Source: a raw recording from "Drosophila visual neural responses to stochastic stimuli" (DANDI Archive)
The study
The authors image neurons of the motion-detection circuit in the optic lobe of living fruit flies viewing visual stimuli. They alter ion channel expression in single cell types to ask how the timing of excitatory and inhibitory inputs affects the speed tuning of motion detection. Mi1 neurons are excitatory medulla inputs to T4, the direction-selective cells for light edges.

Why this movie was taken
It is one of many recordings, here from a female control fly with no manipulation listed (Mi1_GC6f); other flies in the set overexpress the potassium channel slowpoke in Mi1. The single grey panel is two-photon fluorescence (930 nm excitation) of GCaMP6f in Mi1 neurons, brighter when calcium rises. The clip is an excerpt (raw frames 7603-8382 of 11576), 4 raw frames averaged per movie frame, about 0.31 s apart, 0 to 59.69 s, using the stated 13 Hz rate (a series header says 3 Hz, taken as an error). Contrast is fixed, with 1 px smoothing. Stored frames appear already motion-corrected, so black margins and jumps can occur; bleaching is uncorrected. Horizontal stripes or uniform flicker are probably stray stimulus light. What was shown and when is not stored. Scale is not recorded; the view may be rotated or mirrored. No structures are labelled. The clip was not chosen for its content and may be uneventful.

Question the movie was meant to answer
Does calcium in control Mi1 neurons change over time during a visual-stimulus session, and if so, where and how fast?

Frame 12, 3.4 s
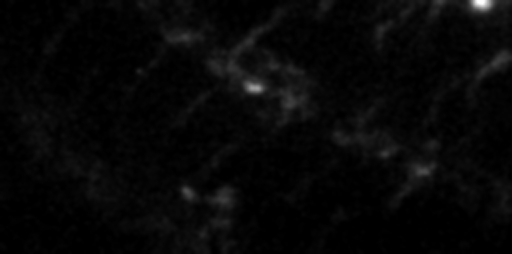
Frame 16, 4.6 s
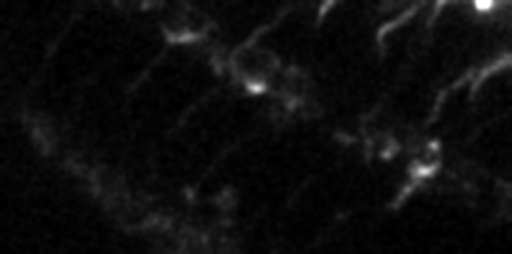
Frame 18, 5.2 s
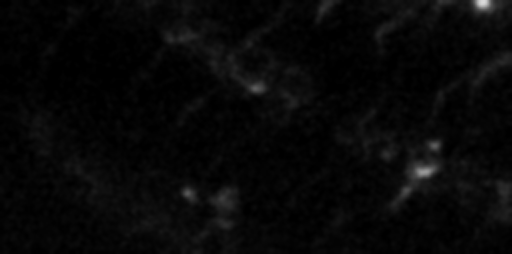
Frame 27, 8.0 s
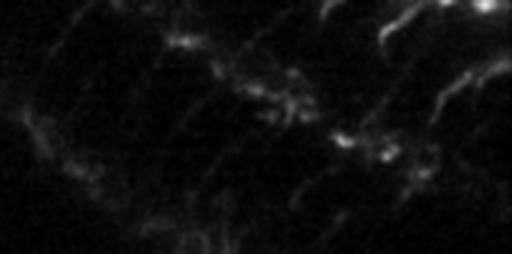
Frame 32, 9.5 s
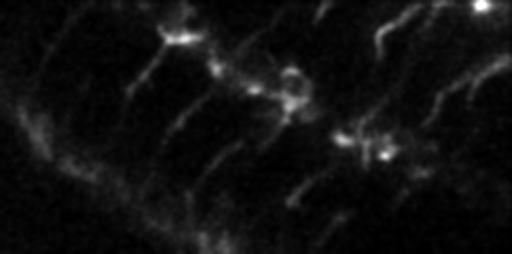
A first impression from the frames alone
Abrupt population-wide falls recur about every 10 s, so the presumed calcium falls are tied to the slow cycle. The notes treat fast shared changes (calcium) and the 10 s cycle (movement) as two layers. However, the sharp falls at 3.4, 13.2, 23.4, 33.2, 43.7 and 52.9 s are themselves spaced about 9 to 10.5 s apart. At each one most arbors and axons dim within about 0.3 to 0.6 s, while one or both lower patches emerge or brighten. The recovery usually takes several seconds (8 to 12, 19 to 22, 28 to 32, 40 to 42.5 and 49 to 52 s), so the waveform is a slow build and a fast drop. Two inferences fit. A repeated stimulus block could end in darkening or low contrast, lowering Mi1 calcium. Alternatively, a body rhythm such as swallowing, gut or muscle contraction could slowly displace the brain and then release it. Other fast swings (24.0, 26.5, 36.9 and 44 to 47 s) do not fall on this phase, so shared calcium changes can still exist separately.

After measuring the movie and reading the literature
Ten-second Mi1 brightness cycle probably follows the stimulus
In this clip, visual neurons of a fly brighten and then dim sharply about every 10 seconds; three other flies share the rhythm and two of those replay the same sequence in step, so the visual stimulus is the likeliest cause, though this was not shown directly for this clip.

What remains untested comes first: no stimulus log, full recording, motion marker or body camera was available, so cause is inferred. Mi1 neurons are ON-responsive columnar cells whose calcium should follow the light pattern the fly sees. The first reader saw sharp falls every 10 s or so and proposed either a repeated stimulus or a body rhythm.

All 6 of 6 falls are real, 27 to 52% in 0.6 s, and the 10 s peak exceeds an autocorrelated-noise null. Both small patches brighten in raw intensity at 6 of 6 falls, which rules out a uniform detector or laser drop. The wording was too strong: the largest falls cluster at one phase, but equally steep fractional falls lie elsewhere, and all 20 falls together do not cluster. The slow build is only a tendency, and one large cell follows another rhythm.

Other movies favour the stimulus. A field-wide period of 9.95 to 10.25 s appears in 4 of 5 flies. One pair, control 3136 and slowpoke 2877, replays the same fast sequence (r=0.72, z=9.43), far above the largest chance match among 15 pairs (5.73), and not when one trace is reversed. Separate animals do not share swallowing or gut movements like this. These two movies also have almost no in-plane shift between bright and dim phases.

For the main clip the case is indirect. Its fast match to 3174 (r=0.50, z=5.43) passes the family-wise 95% limit but not the surrogate maximum, and 3174 lacks the slow cycle; the 4 listed falls in the overlap are not consistently falls there (ranks 0.20, 0.39, 0.12, 0.58). The clip also has a small in-plane shift at 0.1 Hz, and structures exchange visibility between phases. I therefore put stimulus-locked calcium at about 80% here and depth movement at about 15%, while holding about 95% for 3136 and 2877.

The reader was right to suspect that the sharp falls and slow cycle are linked, at least for the largest falls, and right that faster shared changes exist separately. Movement is not supported as the general cause, but cannot be dismissed in this clip, particularly for the two patches, which oppose the field at fast times too.

What the 10 s unit was is unknown: the record does not say and the paper was unavailable. The nearest opened paper already shows Mi1 calcium following light onset and offset (PMC13211874). A neuron type following its stimulus is ordinary; the remaining opposite-sign local signals are seen, but their mechanism is untested.

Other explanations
1. Body rhythm moving the brain in depth: about 15% as main cause in the main clip, under 3% in 3136 and 2877. For: structures swap visibility (hi-lo r 0.73), two patches oppose the rest, and main-clip x shift has 32% of its power at 0.1 Hz (sd 0.66 px; hi-lo shift 0.94 px in the 2x-enlarged image; r 0.34 with brightness). 2282 also shifts (0.44 px). Against: hi-lo shifts are 0.02 to 0.04 px in 3136 and 2877, which have the cycle; sharpness is similar (0.067/0.062 in the main clip); the period is shared by four flies. Depth movement itself was not measurable.
2. Periodic instrument effect (stage, perfusion, laser): about 3%. A shared period would fit, but patches rise as the rest falls, 3174 lacks the cycle, and a fast random sequence shared by two flies does not fit.
3. Stray stimulus light: about 1%. Dark pixels have 1% of their variance at 0.1 Hz.
4. Selection of falls by eye: explains part of the 'falls only at one phase' wording, not the spectrum.
5. Internal Mi1 rhythm: about 1%; does not predict cross-fly sequence matching.

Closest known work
Nearest: PMC13211874 (opened): Mi1 GCaMP6f rises at full-field light onset, settles to a plateau and returns to baseline at offset. Same: cell, indicator, abrupt light-driven rise and fall. Different: known flash stimulus. Left as new: only opposite-sign local signals and the unknown 10 s structure, neither established as biology. 
PMC10256145 (opened): surround contrast changes Mi1 response amplitude and time-course; no 10 s cycle. 
PMC12214772 (opened): brain motion can alter recovered fluorescence by more than the indicator's range, in Drosophila larvae; supports taking rival 1 seriously. 
PMC8371135 (opened): Tm9 calcium falls to ON stimuli; opposite sign, different cell. 
PMC8967382 (opened): L1 carries a sustained luminance signal; different cell. 
PMC9474608: not readable.

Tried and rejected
Frozen 10 s noise: high-passed autocorrelation at 10 s multiples is inconsistent (high in 2282 where cycle edges leak through; one 4.5 in 2877; weak elsewhere). Common phase from raw frame numbers: R=0.90, p=0.026 for four chosen movies at 13 Hz, but 0.04 at 12.9 Hz, and 2420 does not fit; not used. Wider-filter matches of 2877-2282 (z 6.7) and 3136-2282 (z 7.0) reflect the shared 10 s cycle; with the standard filter they are 4.2 and 4.1, below the family limit. Black margins: only occasional, 1 to 3 px. Contrast-block test: absolute fluctuation is larger in the high phase in 3136, 2877 and 2282 but not in the main clip (4.23 against 4.44); undecided.
Could processing have made it? Averaging 4 frames (0.31 s) cannot make a 10 s cycle but blurs the falls' true speed and could alias fast flicker; fixed contrast and gamma 0.9 change percentages, not timing; stored registration could hide in-plane motion; a 60 s excerpt holds only six cycles, so persistence over the session is untested.

